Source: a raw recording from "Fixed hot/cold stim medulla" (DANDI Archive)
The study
The authors use two-photon calcium imaging in live larval zebrafish while the water flowing past is warmed and cooled, to ask how neurons of the medulla (hindbrain) represent hot and cold.

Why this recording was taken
It is one of many. Optical planes were recorded one after another, each during its own run of the same roughly 18 min temperature sequence, to sample many neurons. This is plane index 17 of fish 88, 6 days post fertilisation, nac -/-; Elavl3-H2B:GCaMP6s. The indicator sits in neuronal nuclei; each small spot is a nucleus, brighter when its neuron is active. The field is aimed at the medulla but can include neighbouring regions. Single grey panel, 171 frames of 6.3 s averages, 0-1068 s, 0.893 µm pixels; orientation is not given. Approximate temperatures: 24.8 °C at start, 18.6 at 77 s, 25.2 at 103 s, 31.0 at 162 s, 34.0 at 215-224 s, about 32.3 until 318 s, about 18 at 410-495 s, 25.2 at 542-625 s, 32 at 659-731 s, 18 at 918-970 s, 29 at 1005-1022 s, 25.2 at 1050 s, 30.2 at the end. Limits: averaging hides fast events; smoothed, fixed contrast (gamma 0.75), photon noise, no motion or bleaching correction; focus can drift.

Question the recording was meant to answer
Does nuclear fluorescence change with water temperature, and if so in which cells and when?

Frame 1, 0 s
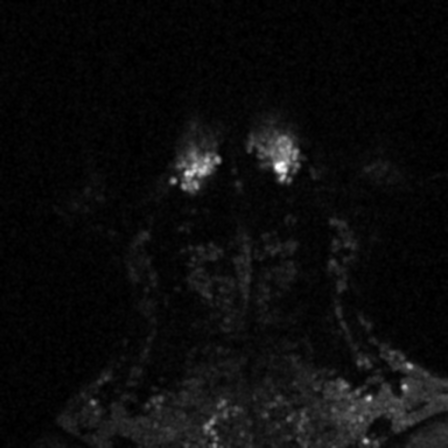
Larval zebrafish are ectotherms, so water temperature directly sets their tissue temperature, and they steer and adjust swimming to avoid harmful heat or cold. In other work on larvae, sensory neurons of the trigeminal ganglia that innervate the head skin carry thermal signals into the hindbrain, where circuits transform them into outputs that track temperature level or its rate of change. Here H2B tethers GCaMP6s to chromatin, so each neuron's nucleus reports the calcium that follows firing. That signal lags and smooths the spikes, favouring sustained activity over brief bursts. The coming cooling, to 18.6 °C by 77 s, and the warming after it test whether cells prefer cold, heat or change itself.

The fish is now near 24.8 °C. Two compact neuronal groups flank the midline, resolved as packed bright nuclei, with a few especially bright cells on each side. Their pairing fits bilateral brain nuclei, but this plane alone does not identify them. Fainter paired patches, lateral bands and the broad, grainy tissue at one end may include non-neuronal autofluorescence. Bright nuclei could be active, or simply rich in indicator or better in focus, so this frame is only a baseline: thermal tuning must appear as change within the same cells.

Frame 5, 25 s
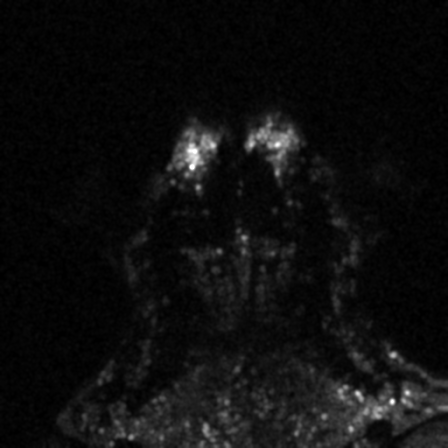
The brain tissue is shifting through the focal plane, so the recording now samples partly different neurons, and no thermal response can be read yet. Within the first 13 s both bright groups change outline together: the compact cluster of very bright nuclei on one side is lost while nuclei farther along both groups come into view. Midline nuclei, the lateral bands and the grainy tissue change at the same time. Such a tissue-wide change fits movement, probably settling after the step to this plane, better than coordinated firing.

The pattern then steadies. One very bright nucleus persists in one group from 13 to 25 s, while an isolated neighbour at its edge dims, through falling calcium or continued drift. The fainter paired patches now resolve into nucleus-sized spots beside the midline, so at least some are probably neurons. The 0 s frame is therefore a poor baseline; later frames, once stable, should serve instead as cooling proceeds.

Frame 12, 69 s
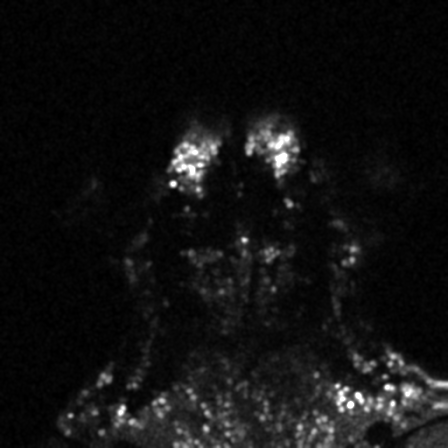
Neurons in several regions brighten as the water cools toward 18.6 °C, which suggests cold-evoked activity. The largest gain is in the lateral parts of the broad tissue, now clearly full of neuronal nuclei, where the regional signal roughly doubles on both sides between 19 and 69 s. The isolated neuron at the edge of one bright group, which had dimmed by 25 s, returns by 50 s and climbs steadily to 69 s. Neurons in the inner part of the opposite group, a small cluster in one paired patch, a bright midline nucleus and a few cells in one lateral band also brighten. Neighbouring nuclei change much less, so a uniform effect of cooling on the indicator cannot explain it all.

The plane still creeps: the far ends of both groups blur and parts of the lateral bands fade. From about 44 s, however, the nuclei keep much the same arrangement from one frame to the next, so movement alone is a poor explanation for so large a gain. An elongated strip at the tissue edge brightens with the neurons; whether it is neuronal is unclear. If these cells are truly cold-activated, they should dim during the coming warming while staying in focus.

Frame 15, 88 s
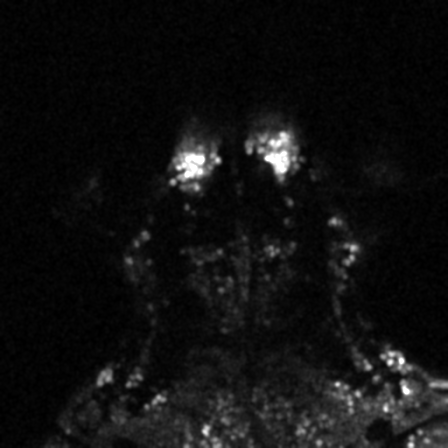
Rewarming begins in this interval, after the low near 77 s, and several candidate cold-activated neurons start to dim, although the tissue is also starting to move. The isolated neuron beside one bright group stays bright through 75 s, weakens at 82 s and has lost about half its signal by 88 s, while a bright midline nucleus fades faster. That timing fits cold-driven firing that ends as the water warms.

The cluster in the lateral part of the broad neuronal tissue also breaks up, while other nuclei appear near the rounded structure at its edge and along both lateral bands. Such exchange of cells points to tissue movement, perhaps driven by the temperature change itself. The core of one bright group brightens as its surroundings fade, which is equally ambiguous.

The hooked cluster in one lateral band keeps its shape. It goes on brightening to 82 s, about 5 s past the temperature low, then loses roughly a quarter of its signal by 88 s. The short overshoot fits the slow nuclear calcium signal, and the fall is the dimming predicted for cold-driven cells, although the next frames must show that it continues.

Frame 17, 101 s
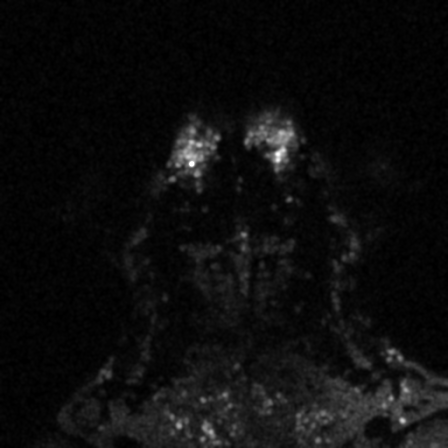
Several neurons lose nuclear calcium signal as the water rewarms toward 25 °C, and the best evidence comes before the largest tissue movement. From 88 to 94 s the brain has already slid by about 1.4 µm, but both bright groups keep a similar arrangement of nuclei while their cores dim. The small cluster in one of the paired patches beside the midline almost disappears, and the hooked cluster in the lateral band loses about another third of its signal but keeps its shape. A drop within one 6 s average fits slow H2B-GCaMP6s decay after cold-driven firing ends. Because the dimming is widespread, though, a focal shift accompanying the slide or the effect of warming on the indicator could contribute.

From 94 to 101 s the plane clearly changes: both groups take on new outlines, the hooked cluster breaks up, and different nuclei appear at the midline and in the broad neuronal tissue. The nucleus that now stands out in one group therefore cannot be called warm-activated. Repeated dimming after the later cold steps, in the same cells, would be stronger evidence for cold tuning.

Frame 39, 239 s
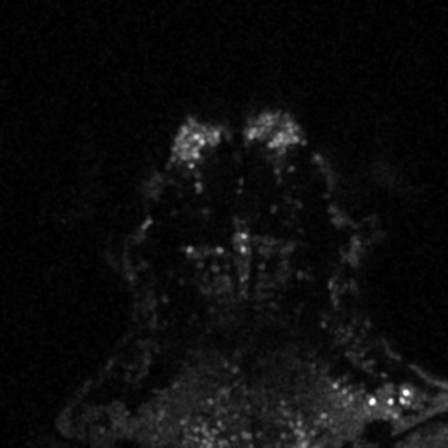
Fast warming briefly activates neurons in one paired patch and in the middle of the broad tissue. As the water climbs from about 29 toward 34 °C, a small oblique cluster in that patch becomes bright at 207 s and stays so to 220 s, and the medial nuclei of the broad tissue gain about a third at 207 s. By 226 s the cluster is dark again, although the water is still near 34 °C and the surrounding patch nuclei keep the layout they had at 214 s. Loss of focus therefore does not easily explain it. Drive from rising temperature, or a short swim-linked burst, fits better than a report of temperature level. The earlier warming to 31 °C at 162 s did not light this cluster, even with similar surroundings in focus. It lies in the patch opposite the cluster that dimmed on rewarming.

The tissue also moves with temperature, sliding about 3.6 µm during the first ramp and 2.2 µm during the second, and partly returning between them. Changes in the bright groups are therefore hard to read. A pair of midline nuclei recurs through 239 s but dims from 207 to 220 s. One of them is probably the midline nucleus that was bright in the cold, so it does not follow temperature level simply.

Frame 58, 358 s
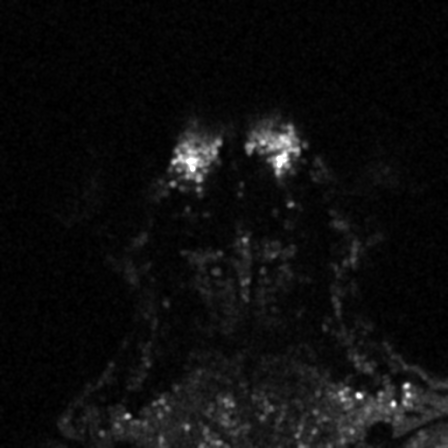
The second cooling reproduces the first cold response on both sides of the brain. While water stays near 32 °C, until 318 s, the tissue holds its layout, and sustained heat recruits no large new population. The midline pair stays bright, but two nuclei in one paired patch fade by 258 s, so their activity does not follow temperature level.

As cooling begins, matching inner portions of both bright groups brighten by 339 s and strongly by 358 s. At 339 s their trailing nuclei are still in register, which favours a real calcium rise, probably from cold-driven input. By 358 s, however, the far ends blur and nuclei in the broad tissue exchange, so movement adds to the later gain.

One round nucleus in each paired patch brightens slowly from the plateau to 339 s, then dims. Starting before the cooling, this is not a cold response. The lateral nuclei in the broad tissue weaken by 320 s, through falling heat drive or early drift.

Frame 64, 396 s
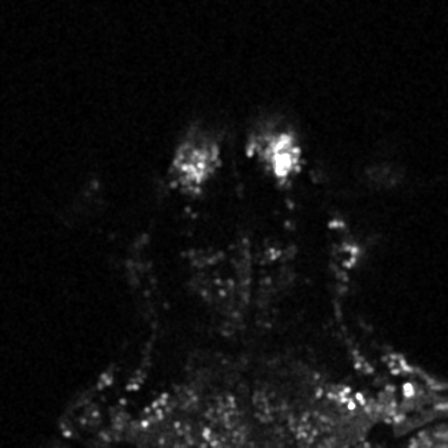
Deepening cold, still short of the roughly 18 °C low, brings up a wider set of neurons. In one lateral band a hooked cluster starts to gain calcium signal by about 383 s, near 22 °C, and reaches about three times its warm level by 396 s, when a short row of cells beside it is bright too. It is probably the hooked cluster that was bright in the first cold step and weakened on rewarming, so its return supports cold-driven activity. A small cluster in the paired patch on that side and lateral neurons on both sides of the broad tissue also brighten.

The two bright groups now diverge: one core climbs steadily, while the other loses its brightest spot, so the matched response I described does not persist. Lateralised input could do this, but so could tissue tilt, since midline nuclei and the round patch nuclei fade as different cells emerge beside them. I earlier called repetition stronger evidence; it is weaker than I implied, because temperature-locked movement would repeat too.

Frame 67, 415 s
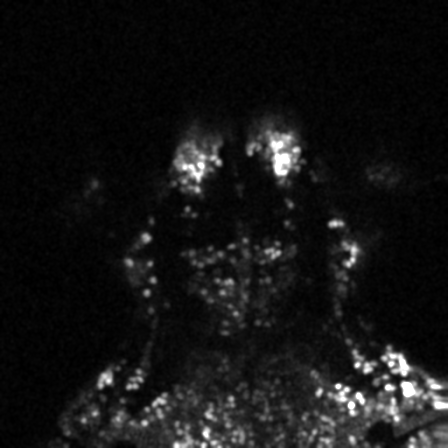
As the water reaches about 18 °C, nuclear calcium rises further in lateral neurons on both sides of the brain. The clearest gain is in the lateral cluster beside the broad tissue, on the hooked cluster's side, where the regional signal grows by about two thirds between 396 and 415 s in a recognisable arrangement. The hooked cluster and its short row hold their shape and brighten too, as a maintained cold response would.

In the opposite lateral band, several separate nuclei become bright by 415 s, about 20 to 30 s after the hooked cluster, and nuclei in both paired patches gain signal at the same time. These could be delayed cold-responsive cells. Slow drift, under 1 µm sideways here, could still bring some into focus, but the nuclei keep their arrangement from frame to frame unusually well, so neuronal recruitment is the likelier main cause. The edge strip brightens as well and now breaks into a few separate nucleus-sized spots, so at least part of it is probably neuronal.

The weaker of the two bright groups partly recovers while the other's core stops climbing. This weakens the case for lasting lateralised input and fits changing tilt.

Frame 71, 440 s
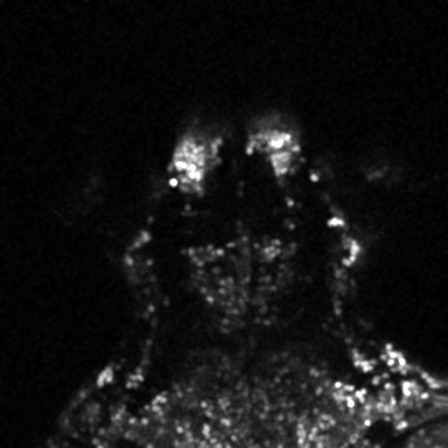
The water is now held near 18 °C, and two isolated neurons, roughly mirrored across the midline at the outer flanks of the bright groups, gain nuclear calcium signal together. Both emerge near 427 s and climb through 440 s, one becoming among the brightest nuclei in its group. A delayed response to sustained cold in matching neurons could produce this. One may be the isolated edge neuron that rose in the first cold step, though its identity is uncertain.

Other neurons are already past their peak. The lateral broad tissue on the hooked cluster's side is brightest at 421 to 427 s and has lost nearly a fifth by 440 s, and the separate nuclei in the opposite lateral band begin to fade too, all without any rewarming. The hooked cluster stays near its maximum and its short row climbs to its own, so these cells run later than the broad tissue.

Slow focal drift remains a rival for the flank neurons and groups. A dark seam opens across the group whose core had been climbing, and that core fades as the opposite one brightens, which looks like a change of tilt.

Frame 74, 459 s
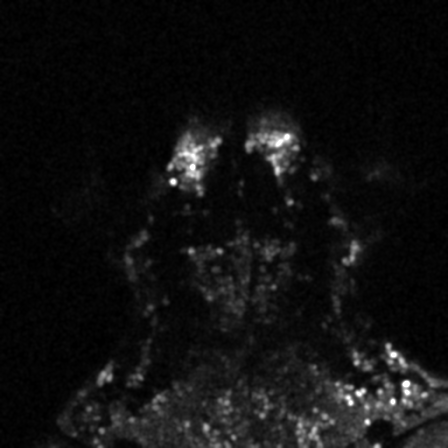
Much of the tissue loses signal while the water stays near 18 °C, so the cold no longer sustains the brightness of several candidate neurons. The short row in the lateral band falls close to its surroundings by 452 s. The neighbouring hooked cluster weakens too, losing about half its signal by 459 s, but keeps its shape and stays at more than twice its warm level. Fading after cooling ends would fit neurons driven by falling temperature, or adapting within tens of seconds, with H2B-GCaMP6s decay trailing their firing. Because the temperature is constant, a direct effect of cold on the indicator's brightness cannot explain the fall.

The mirrored flank neurons also part: one stays bright while the other has largely faded by 452 s, which weakens the case for a matched response.

The edge strip dims with the neurons. The seam in one bright group closes, a sign that slow focal movement continues, but the nuclei elsewhere keep much the same arrangement, so drift is probably a minor part. Some lateral nuclei in the broad tissue stay bright, so the loss is not uniform. They may be tonically active, or simply better in focus.

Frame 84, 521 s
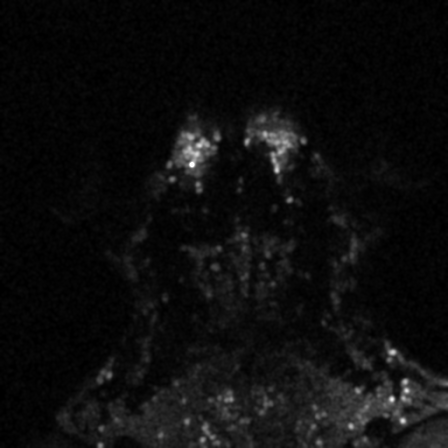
As the water leaves the cold plateau and rewarms after about 495 s, the hooked cluster in the lateral band loses its remaining cold signal. After its earlier fall it had held steady from 459 to 496 s, at more than twice its warm level, so its response to cold seems to have an early peak followed by a lasting part. It begins to weaken by 503 s, at the first rise in temperature, is clearly dimmer at 509 s while the nearby tissue keeps much the same layout, and merges with the band by 521 s. It also dimmed on the first rewarming, so this strengthens the case that cold maintains some of its firing.

The isolated flank neuron behaves differently: bright to 477 s, it has lost nearly half by 490 s, before warming, and only partly recovers. Adaptation to constant cold could explain this, although the tissue briefly changes at 484 s. One core neuron in the same group stays bright throughout, so it does not follow the return from cold.

By 521 s the outlines of both groups change and many lateral nuclei in the broad tissue fade. Renewed movement with warming therefore probably exaggerates the final loss, including part of the hooked cluster's.

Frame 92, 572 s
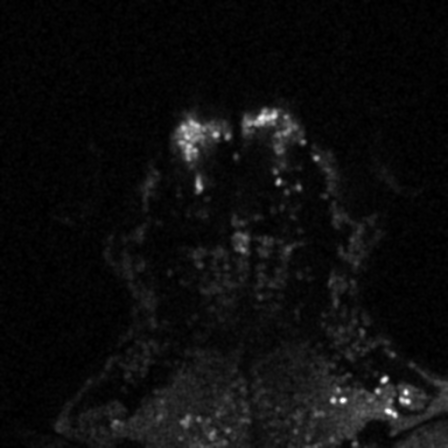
The return to about 25 °C, reached near 542 s, shifts which neurons are sampled again, much as the first rewarming did: the tissue slides by about 3 µm and both bright groups change outline between 528 and 540 s, when the bright core neuron disappears. I said this neuron did not follow the return from cold, but its later loss leaves that unsettled: it could be delayed calcium decay or simply loss of focus.

Neurons in the lateral broad tissue flare from 540 to 553 s, most densely around the rounded structure on the hooked cluster's side, and have largely faded by 565 s. Most of this happens after the water has stopped warming, so it is not a report of cold. Spontaneous or swim-linked firing could produce it, but the plane is still moving.

Two midline nuclei sharpen over the same step, then dim gradually from 553 to 572 s although the water is steady. If they are the midline pair seen during the earlier heat, this could be a transient response to warming followed by decay; their arrival with the shift makes that uncertain.

With temperature constant, the trailing nuclei behind one group brighten by 565 s, and the inner part of the opposite group brightens through 572 s. The groups' outlines are then fairly stable, so spontaneous firing is plausible.

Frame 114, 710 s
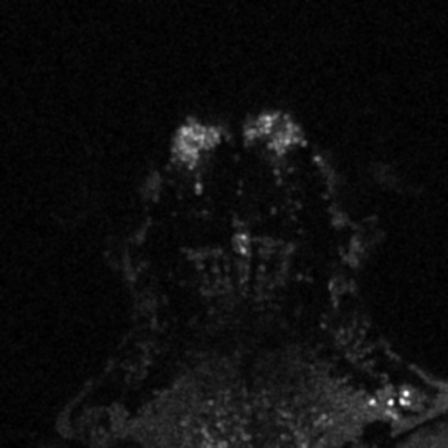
Warming again lights up the oblique cluster in one paired patch. It is bright from 647 to 666 s, as the water passes about 30 and reaches 32 °C, and dark by 672 s although the water stays warm. The surrounding patch nuclei are arranged much the same just before and just after, so loss of focus is a poor explanation. Medial nuclei of the broad tissue brighten with it, and the combined pattern closely repeats that of 207 to 220 s. Firing driven by rising heat, or by swim attempts that heat provokes, is therefore likely; steady warmth does not sustain it.

The midline pair does not report the onset of warmth. Both nuclei are faint at 609 s and clearly brighter by 622 s, while the water is still near 25 °C and before warming begins at 625 s. They dim in part from 653 to 666 s, as the tissue slides by about 2.4 µm, and are bright again from 678 to 710 s near 32 °C. Spontaneous activity or slow focal change could explain their rise, so their brightness on both 32 °C plateaus is weak evidence for warm activity.

Some cells in both bright groups stand out at 641 and 666 s and most fade by 685 s. Both group cores are dimmer at 710 than at 616 s, possibly through reduced firing or warming of the indicator.

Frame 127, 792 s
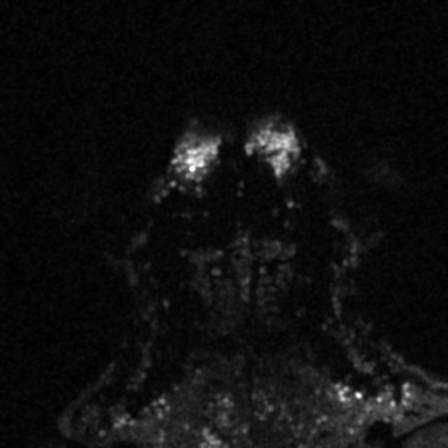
Cooling from the 32 °C plateau after 731 s again goes with rising nuclear calcium in both bright groups. One neuron at the trailing margin of one group stands out by 735 s and climbs through 779 s. Its neighbours largely keep their arrangement until 766 s, so cooling-driven firing is plausible, although its first gain is very close to cooling onset. In the opposite group, the inner trailing cells brighten strongly only at 779 to 792 s, as outlines change, so movement probably adds to that gain.

The midline pair persists to 766 s, weakens at 779 s and is almost lost by 792 s. This fits withdrawal of warm drive, but loss of focus is equally possible because the trailing nuclei fade and flank nuclei emerge together. In the broad tissue, the very bright lateral nuclei give way to a different set, also suggesting movement.

A round nucleus in each paired patch becomes clearer by 754 to 766 s, much as before the previous cooling, but temperature-linked drift could repeat too.

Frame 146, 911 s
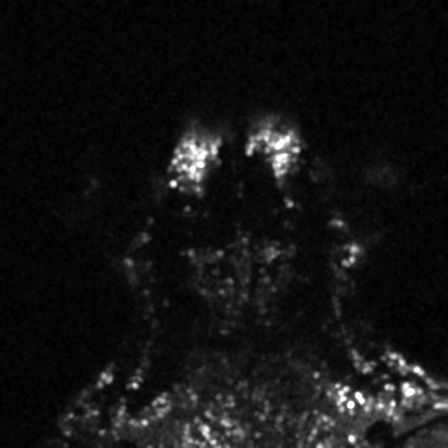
The approach to 18 °C, reached near 918 s, coincides with a broad rise in nuclear calcium, and the hooked cluster in the lateral band brightens with cold for a third time. It shows no lasting gain through 873 s, begins to rise by 892 s and is strong at 911 s in a recognisable shape, supporting repeated cold-driven firing, probably relayed from thermal sensory input. An isolated flank neuron also becomes very bright, although it was already visible by 810 s.

Lateral nuclei in the broad tissue rise over the same period, with several bright by 892 s, and many more on both sides follow by 911 s. The plane at 911 s closely resembles that at 69 s, when the water was also near 19 °C and falling, and the lateral broad tissue is equally bright in both. The same cells therefore seem to respond again to a similar cooling. The rounded structure beside them stays in place, so sideways movement is small. Some round patch nuclei give way to others and the tissue between nuclei darkens, so a cold-linked focal shift may add to the rise. The edge strip brightens too, with nucleus-sized spots along part of its length.

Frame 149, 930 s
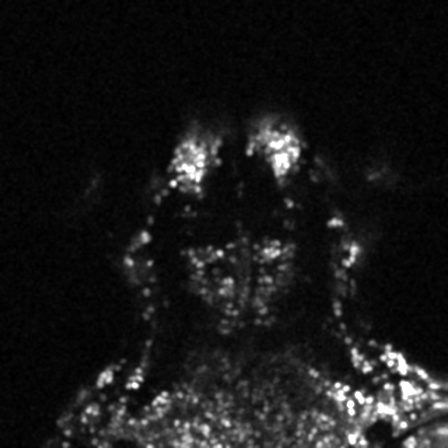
Neurons held near 18 °C keep a high nuclear calcium signal, and between 924 and 930 s a sudden burst adds to it across much of the field. The hooked cluster stays bright and keeps its shape from 911 to 930 s, continuing into the cold plateau. Lateral nuclei of the broad tissue on the same side, already bright, gain a further 40 per cent or so within one 6 s average. Nuclei along the band opposite the hooked cluster and in both paired patches gain about half or more at the same moment, and the separate nuclei of the opposite band stand out as they did at 415 s, early in the previous cold plateau.

The plane appears to hold: the nuclei keep nearly the same arrangement, the tissue does not slide, and the dark centre of the rounded structure remains dark, gaining only a little haze. A focal step is therefore an unlikely cause. The step is also too abrupt to be the gradual cold response, since the water temperature hardly changes. A synchronous burst, perhaps tied to an attempted swim or struggle, fits better, but the tail was not recorded. The gain is not universal: the isolated flank neuron dims slightly, so it is not a change of imaging brightness.

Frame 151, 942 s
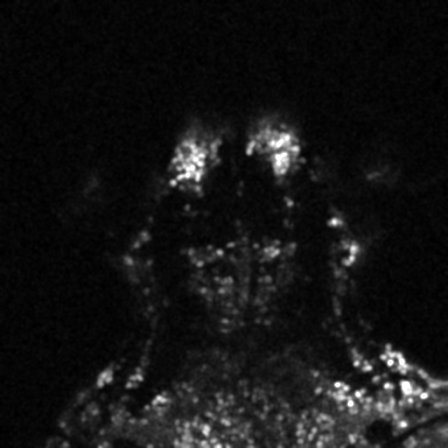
Neurons across much of the field lose nuclear calcium signal while the water stays near 18 °C, undoing the sudden gain at 930 s. Nuclei in both paired patches, the opposite lateral band and the broad tissue dim progressively at 936 and 942 s, while keeping their arrangement. By 942 to 948 s they are back near their level just before the burst. An abrupt rise followed by a fall over 10 to 20 s fits a brief, widespread burst of firing with slow indicator decay, perhaps linked to an attempted swim. The dark centre of the rounded structure loses its haze at the same time, as expected if the haze was light from the bright neurons around it.

The cells differ. The hooked cluster and the compact cells beside it go on brightening to 936 s and are only modestly weaker at 942 s, so they ride on a slower cold response as well as the burst. The separate nuclei in the opposite band fade markedly, as they did on the previous cold plateau, and may take part mainly in brief events. This again favours the hooked cluster for activity that outlasts the burst; its opposite-side counterparts remain doubtful.

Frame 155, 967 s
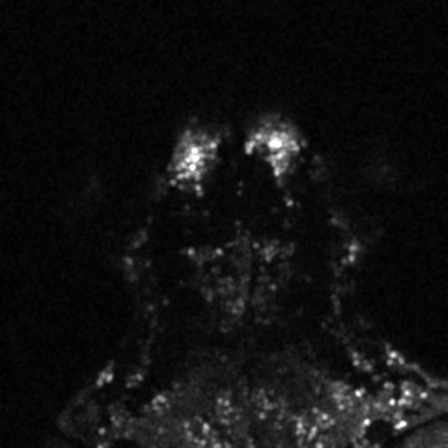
Neurons in the lateral band and lateral broad tissue keep losing nuclear calcium signal before the water rewarms, which begins near 970 s, so constant cold does not hold their activity at its peak. The compact cells beside the hooked cluster fade step by step and are close to background by 961 s. The hooked cluster dims more slowly: it halves between 942 and 967 s but still keeps a partial outline at about twice its warm level, much as it did late in the previous plateau. That plateau also showed a neighbouring row falling first, roughly 40 s after 18 °C was reached. A repeat in the same order fits neurons that respond most to falling temperature or adapt to constant cold, with a smaller lasting part in the hooked cluster, all trailed by slow indicator decay. A fall lasting some 30 s is probably too long for the brief burst alone.

The layout stays steady, so drift is a minor cause here, although in one bright group the trailing cells fade while a core nucleus farther forward brightens. The edge strip dims with the neurons. A few lateral nuclei in the broad tissue stay bright, so the loss is selective.

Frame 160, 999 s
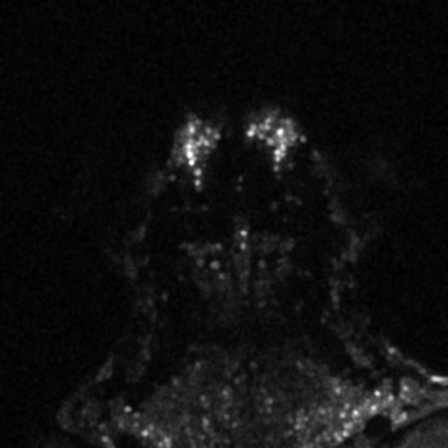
Rewarming toward 29 °C again goes with lost nuclear calcium in neurons that were bright in the cold, but this time the tissue moves with it. The remaining lateral-band cells, probably the hooked cluster, hold at about twice their warm level from 967 through 980 s, weaken by 986 s and merge with the band by 993 s. The core of one bright group and many lateral nuclei of the broad tissue dim over the same period. The brain slides by about 1 µm by 986 s and 2.7 µm by 993 s, so only the first step of this loss, when both groups still keep much the same layout, is reasonably clean. Removal of cold drive plus slow indicator decay fits that step, and the two earlier rewarmings showed the same fall.

The midline pair does the reverse: one nucleus emerges faintly at 993 s and both are bright at 999 s. Warm-driven firing is plausible, but by 999 s both groups are rearranged, the isolated flank neuron fades, and a new set of lateral nuclei and part of the edge strip brighten. The pair's return with this shift, as on the previous rewarming, makes loss and recovery of focus at least as likely.

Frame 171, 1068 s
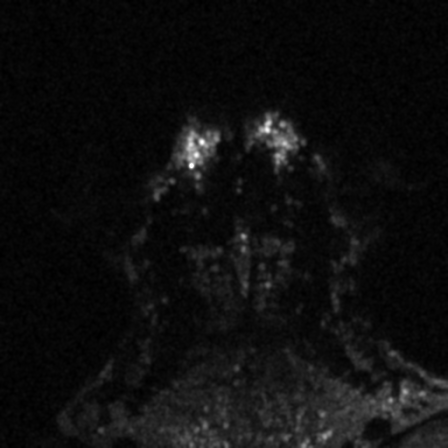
Neurons in the lateral broad tissue flare briefly during a cooling step that stays warm. Water leaves 29 °C after 1022 s for about 25 °C at 1050 s. A few nuclei beside the edge strip are already bright at 1011 s but fade by 1030 s. The flare begins at 1036 s, a dense set of nuclei is bright at 1043 s with fewer on the opposite side, and most of the gain is gone by 1049 s, while the water is still cooling. Firing driven by falling temperature should have continued, so a short widespread burst, perhaps swim-linked, fits better. Neurons in the same part of the tissue flared at 540 to 553 s, mostly at steady 25 °C, which also argues against a need for cooling. Unlike the burst at 930 s, though, the plane is changing here: the dark centre of the rounded structure fills in and the tissue slides, so focus adds to the flare.

The midline pair fades at 1043 s, returns at 1055 s near 26 °C and weakens with final warming. This contradicts simple warm activation, though focus is changing.

The recording shows repeatable calcium changes with temperature, but temperature-linked movement prevents secure tuning of most individual cells without registration.

